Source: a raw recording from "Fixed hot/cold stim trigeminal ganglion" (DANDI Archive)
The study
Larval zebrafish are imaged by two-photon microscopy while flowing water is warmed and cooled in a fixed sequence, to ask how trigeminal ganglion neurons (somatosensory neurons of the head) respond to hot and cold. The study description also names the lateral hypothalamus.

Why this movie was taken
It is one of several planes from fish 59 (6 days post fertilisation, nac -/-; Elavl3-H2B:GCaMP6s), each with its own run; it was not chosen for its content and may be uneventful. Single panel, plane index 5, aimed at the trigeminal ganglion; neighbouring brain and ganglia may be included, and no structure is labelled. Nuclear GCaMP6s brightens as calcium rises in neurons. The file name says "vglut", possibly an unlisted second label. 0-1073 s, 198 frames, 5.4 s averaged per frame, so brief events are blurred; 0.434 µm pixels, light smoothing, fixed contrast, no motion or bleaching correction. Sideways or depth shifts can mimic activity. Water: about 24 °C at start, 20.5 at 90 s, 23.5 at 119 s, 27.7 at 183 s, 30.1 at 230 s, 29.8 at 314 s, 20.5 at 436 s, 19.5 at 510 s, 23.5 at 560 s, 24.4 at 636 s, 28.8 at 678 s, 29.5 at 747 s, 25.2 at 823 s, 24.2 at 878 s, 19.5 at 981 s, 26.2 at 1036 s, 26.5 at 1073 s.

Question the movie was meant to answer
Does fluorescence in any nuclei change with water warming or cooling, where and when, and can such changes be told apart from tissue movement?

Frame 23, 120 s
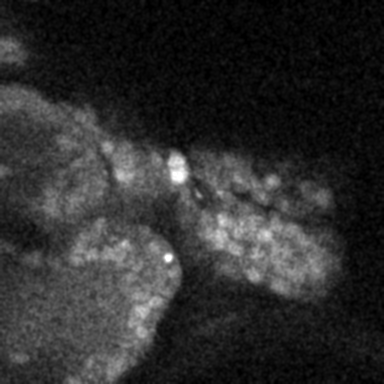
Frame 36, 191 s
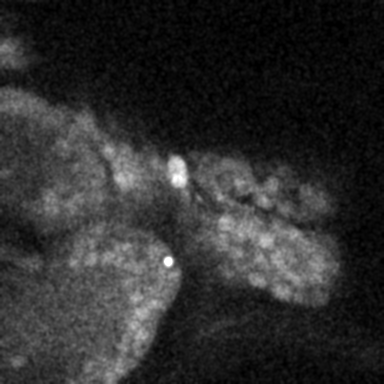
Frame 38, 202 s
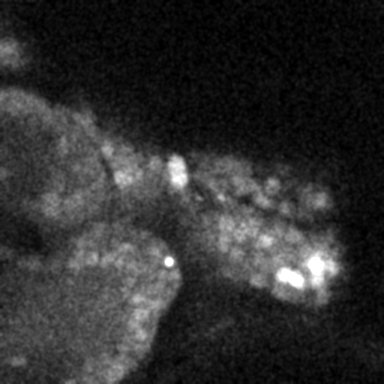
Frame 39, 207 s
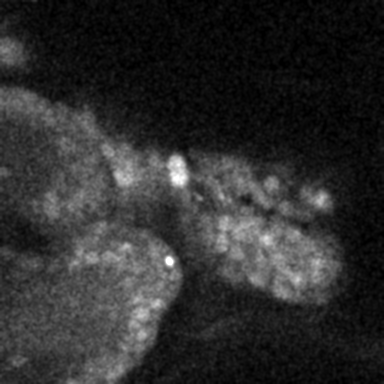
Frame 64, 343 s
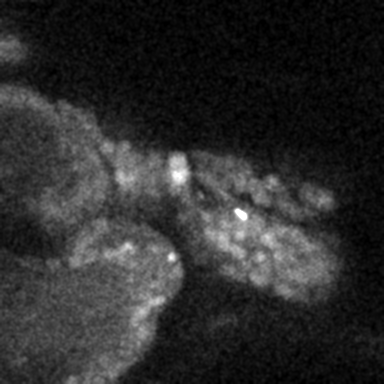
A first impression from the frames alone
Separate nuclei in the far-end group switch on and off together within single frames. Seen: the pair and the separate patch are unremarkable at 196 s, saturated at 202 s and nearly at baseline by 207 s. They co-flare again at 174 and 670-692 s. Inference: skin endings that each crossed a threshold during a slow ramp would be expected to start at scattered times. Such synchrony suggests a shared trigger, such as a swim or skin strain, overlapping receptive fields, or coupling between somata. Each 5.4 s frame is an average, so true synchrony is unresolved.

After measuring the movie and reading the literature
Separate sensory neurons in a ganglion flash together
In a young zebrafish's head sensory ganglion, the same few separate neurons brightened together in seven short bursts, all while the water was above 26 °C, and similar joint bursts (not always in warm water) appear in all five other recordings checked, but what triggers them is unknown.

What triggers these bursts is untested: there is no tail or muscle recording, no block of coupling, and 13 raw frames are averaged into each 5.4 s frame. Their link to warmth did not reach significance when the temperature trace was rotated (p 0.058 here), because a recording holds only two or three warm periods.

What is seen is joint firing. Sensory neurons that each crossed a private threshold should start at scattered times. In this ganglion a touching pair and a patch near the tip go from ordinary to saturated and almost back around 201 s, with a dark gap between them. Seven such bursts occur, each with four or five of five spots. Six of seven pair events coincide with the patch, where shuffling inside the warm windows gives 0.8 and never more than four. When spots were chosen on the first half of the registered movie and tested on the second, four of four distant pairs still fired together, median r 0.68 against a chance limit of 0.06. Lockstep is imperfect: one spot fires alone at 163 s and half the pair barely joins at 250 s.

The held-out test also passed in five of five other movies, from three fish in all, most weakly in plane 2 (median r 0.17). Plane 4 shows a matching pair and patch. Warmth is less general. Bursts above 26 °C number 7 of 7 here and 28 of 30 over planes 5, 4 and 0 of this fish, but 12 of 15 and 7 of 11 in the other fish, and 2 of 10 for the group picked in plane 2.

Could processing have made it? Averaging can turn events seconds apart into one frame, and can hide a twitch. Clipping hides the peak of frame 38. Neither creates two bright sources with a gap, repeated at the same spots. Lateral shift, background and sharpness are ordinary in frame 38, and no resting object at the site in four planes is bright enough to be carried in. Frames 124-128 are disturbed, and the fast fall is unusual for a nuclear indicator.

A brief movement straining shared skin leads, at about 40%. No displacement or brain partner accompanies the bursts, though slightly low sharpness in three movies leaves room for it. Coupling and local water fluctuations remain open. The inference of a shared trigger is thus supported, but not its nature.

The record holds no results. The nearest paper opened, PMC10423815, reports strong unexplained transients in zebrafish trigeminal neurons. What is left as new is that separate cells fire together. The raw 2.4 Hz frames would be the first test.

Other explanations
(1) Independent threshold crossings on a shared ramp, about 10% alone. For: slow warm elevation (tip 0.18 cool, 0.26 hot), solo events. Against: joint counts far above shuffles within warm windows. (2) Coupling between somata or spread through satellite cells or ions, about 20%. For: compact group (about 25 um or less), nothing else follows in the brain. Against: no test made; distant partners in other fish (33-38 um) fit it less well. (3) Overlapping receptive fields with local water-temperature or flow fluctuations, about 20%. For: warm-gated cells would share them. Against: the three slow warm-elevated control spots in view do not follow well (r -0.14 to 0.29 for two of them). (4) Movement carrying bright cells into the plane, about 4%. Against: static brightness in four planes is at most 0.25-0.34 raw units while the flare reaches the 0.51 ceiling; bursts survive registration. Lateral registration cannot exclude depth shifts. (5) Spill from one cell, about 4%: the dip and changing ratios argue against, but axial blur may join spots inside the patch. (6) Detector or frame artefact, about 2%: background unchanged. Oddity against ordinary nuclear GCaMP6s: the fall is fast (median next-frame residual 0.06 here, 0.16-0.40 in most others); cause unresolved, and the median baseline can exaggerate it.

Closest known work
Nearest, opened in passages: PMC10423815, calcium imaging of larval zebrafish trigeminal and lateral-line neurons; strong spontaneous transients in trigeminal afferents in many recordings, source unclear, possibly intrinsic or efferent. Same: unexplained strong transients. Differs: mechanical stimuli; the passages read show neither synchrony between separate cells nor temperature. Left as new: the joint firing of separate cells, and in fish 59 its warm bias. PMC12140901 (opened in passages): clustered firing of adjacent neurons in mouse dorsal root ganglion after nerve injury, triggered by vessel movement through Piezo2; poking evoked none in 8 normal isolated ganglia. Same: adjacent sensory somata firing together. Differs: injury, mouse. PMC6947483 (opened in passages): lateral-line efferents copy motor commands and suppress afferents. Not opened: PMC5985529.

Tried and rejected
Whole-frame flash, background jump, lateral shift, blur: rejected for frame 38; frames 124-128 less clean. Bright neighbour-plane cells moved in: too dim. Stimulus clock: no match across runs, weak test. Brain partners: none above r 0.4; in plane 0 2.5% of upper-ganglion pixels exceed 0.4. Spots in checks were chosen on warm-period brightness and then correlation, so those r values are biased; a check repeats the test on held-out data. Narrowed after a check: 'warm-period bursts in every movie' was dropped. Not possible here: order of onset, movement record, blocking coupling, unaveraged frames, and identity of the ganglion.

